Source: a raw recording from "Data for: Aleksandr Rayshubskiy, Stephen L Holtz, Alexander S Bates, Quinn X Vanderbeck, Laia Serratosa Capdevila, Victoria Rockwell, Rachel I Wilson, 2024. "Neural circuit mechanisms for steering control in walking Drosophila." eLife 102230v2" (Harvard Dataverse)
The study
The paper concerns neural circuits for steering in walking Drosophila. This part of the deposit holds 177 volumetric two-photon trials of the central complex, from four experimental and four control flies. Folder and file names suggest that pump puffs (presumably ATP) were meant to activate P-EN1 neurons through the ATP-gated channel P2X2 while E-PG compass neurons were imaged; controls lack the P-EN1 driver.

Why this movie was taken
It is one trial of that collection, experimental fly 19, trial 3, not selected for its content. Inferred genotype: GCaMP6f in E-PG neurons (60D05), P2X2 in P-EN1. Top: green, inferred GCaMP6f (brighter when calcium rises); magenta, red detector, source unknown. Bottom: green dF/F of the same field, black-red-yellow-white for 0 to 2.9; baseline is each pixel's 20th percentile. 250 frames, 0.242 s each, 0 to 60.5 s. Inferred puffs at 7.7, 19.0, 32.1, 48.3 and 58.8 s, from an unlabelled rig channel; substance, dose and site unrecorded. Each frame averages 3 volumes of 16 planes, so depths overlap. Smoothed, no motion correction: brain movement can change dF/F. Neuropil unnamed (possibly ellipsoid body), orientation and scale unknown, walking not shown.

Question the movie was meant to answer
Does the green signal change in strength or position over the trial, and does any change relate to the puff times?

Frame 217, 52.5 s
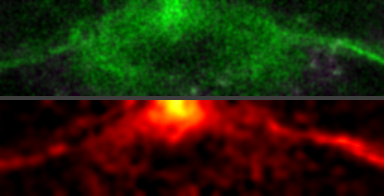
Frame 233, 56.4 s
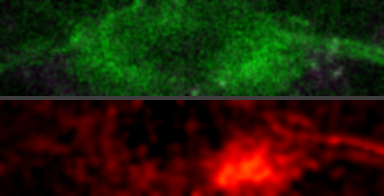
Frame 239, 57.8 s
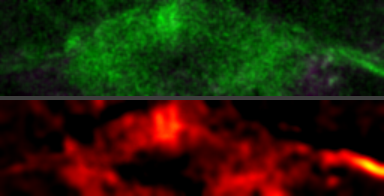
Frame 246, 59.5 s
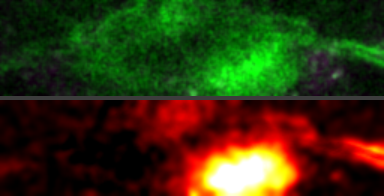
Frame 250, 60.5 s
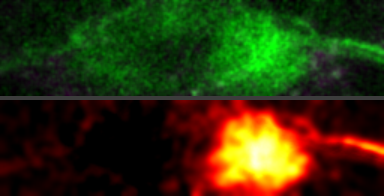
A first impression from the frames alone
A strong, stable compass bump is replaced by a distant one, and both coexist briefly. Frames: the crown bump is strong at 58.6 s and nearly saturates by 59.0 s. By 59.5 s the low process side is saturated, and the crown is still faintly active in place with a dim gap between. The second puff looks similar at 19.4 to 19.7 s. Known: turning input through P-EN1 should carry a bump through neighbouring wedges, whereas strong distant drive can make the bump jump. Inference: the puff may ignite a fixed E-PG set and inhibition then removes the old bump, so the pathway would act as a position-setting input, not only a rotation signal. A fast sweep hidden by volume averaging, or a route along the cropped lower rim, remains possible.

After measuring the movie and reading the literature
ATP puff makes fly's compass bump jump sites
In 19 of 19 puffs measured in two flies, a puff that should excite the fly's turning neurons was followed by compass activity at one repeatable place, as the source paper already reports; a clean swap between two distant places, with both briefly lit, was clear in only one of them.

In flies, a single patch ('bump') of E-PG activity on the ellipsoid body serves as a compass needle that P-EN1 neurons normally rotate. The first reader saw the crown bump give way to one on the far lower flank after the 58.8 s puff, both visible at once, and proposed that the puff sets a position.

Three decisive tests could not be run: single unaveraged volumes, a recording of P-EN1 or inhibitory cells, and a usable no-puff trial of this fly. What follows is description plus inference.

The swap is in the pixels. Crown dF/F goes 2.18, 1.73, 0.65, 0.16 while the flank goes 0.09, 1.28, 3.38, 3.63 (frames 244-247). The crown bump was not stable, however: it had formed about 1.2 s earlier.

The firmest claim is the fixed destination: 5 of 5 puffs here and 14 of 14 in three fly 17 movies converge on one site within each movie (cosine 0.91-0.98, random about 0.43), but the 8 puffs of one control movie do not (0.37). That is two experimental flies and one control fly. Some fly 17 puffs began near the target, so not all are jumps, and bumps sometimes appear near the puff time in the control too.

The coexistence is much weaker. Four of 5 puffs show old and new patterns in the same frame, 2 of 5 with a good two-site fit, and 2 of 14 in fly 17. At 7.7 s, and in a fly 17 trial, activity partly runs along the lower rim. Only the 58.8 s event is a clean swap. Even there the fading bump leans toward the process side (+0.29 and +0.20 residual), and a sweep by that route stays possible; the left route is disfavoured by simulation. Two-site frames also occur without a puff.

Averaging could have produced the overlap: each frame pools three volumes and all depths, and the crown falls about as fast as other fast falls in this movie. An instant jump plus indicator decay looks the same. Cropping at the upper and lower edges may hide part of the route.

The source paper (PMC12279373) already reports the main result: ATP on P-EN1 dendrites makes the bump jump, controls rarely do, and in a given experiment the bump tended to jump to the same location in every trial. A published model also gives abrupt jumps in a fly-like ring (PMC7419142). Fixed-site drive is therefore supported and known; removal of the old bump by inhibition is untested; two simultaneous bumps are unproven.

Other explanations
1. Instant jump plus indicator decay and 3-volume averaging, with no real coexistence: about 65-70% for the overlap itself. For: crown falls 1.73, 0.65, 0.16 (tau about 0.2 s); its one-frame ratio 0.37 lies among the fastest falls in the movie (from 0.30; several of these also follow puffs). Against: frame 245 crown is still 80% of its pre-jump height, though within-frame averaging can give that.
2. Fast sweep along the process side at 58.8 s: about 30%. For: right-of-crown residual +0.29 and +0.20; right-upper near the detection bound; travel along the lower rim at 7.7 s and at fly 17 trial 9, 59.0 s. Against: right-upper has zero residual over the two-site mixture. A sweep by the left side is disfavoured.
3. Spontaneous movement coinciding with the puff: under 2% for the common site (19 of 19). But two-site frames also occur away from puffs (for example frames 93, 101, 239), so overlap is not puff-specific.
4. Brain motion, focus or saturation: under 3%. Opposite changes about 100 px apart, clipping at most 1%; but frames 246 onward could not be registered and slow drift exists over the trial (y SD about 3 px).
5. ATP or pressure acting directly on E-PG: under 5%, resting on 1 control movie here and the paper's control.
6. Pure angular-velocity rotation by a fixed step: unlikely, since end site does not follow start site (pre cosine 0.56, post 0.91).

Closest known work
Nearest: PMC12279373 (opened), the source paper. Same experiment, same fixed-location jump, genetic control. Left as new: only a frame-level description of the transition (overlap in some puffs, partial travel in others), which averaged frames cannot resolve.
PMC7419142 (opened, Pisokas et al. 2020, model): the fly-like circuit can jump abruptly between headings, the locust-like one moves gradually. Differs: simulated heading stimuli, not P-EN1 stimulation.
PMC5440168 (opened, Turner-Evans et al. 2017): P-EN as angular-velocity input; says distant E-PG activity is likely to be suppressed, citing Kim et al. 2017. Differs: no local ATP jump.
PMC10881397 (opened): P2X2/ATP on PFL2 cells, not to move the E-PG bump. PMC10881393 (opened): bar jumps and FC2 stimulation.
PMC6320684 and PMC7688015: ids recalled for Green 2017 and 2019, not openable, so untested; the source paper credits Green et al. 2019 for the same jump. Kim et al. 2017 is known here only through citing papers.

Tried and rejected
Single-frame library fit: worse than two sites at 58.8 s, but better at frames 81 (0.865 against 0.795) and 202 (0.749 against 0.707), so the two-site model is not general. Whole-frame registration after frame 245: locks onto the bump, unusable. fly19_trial11 as same-fly baseline: stripes. Distance-dependent jump or glide: not tested. A statement in my earlier draft that each fly has its own target site was not measured (both flies' sites are on the lower right) and is withdrawn. Green 2017/2019 could not be opened; a search for Kim 2017 did not find it.

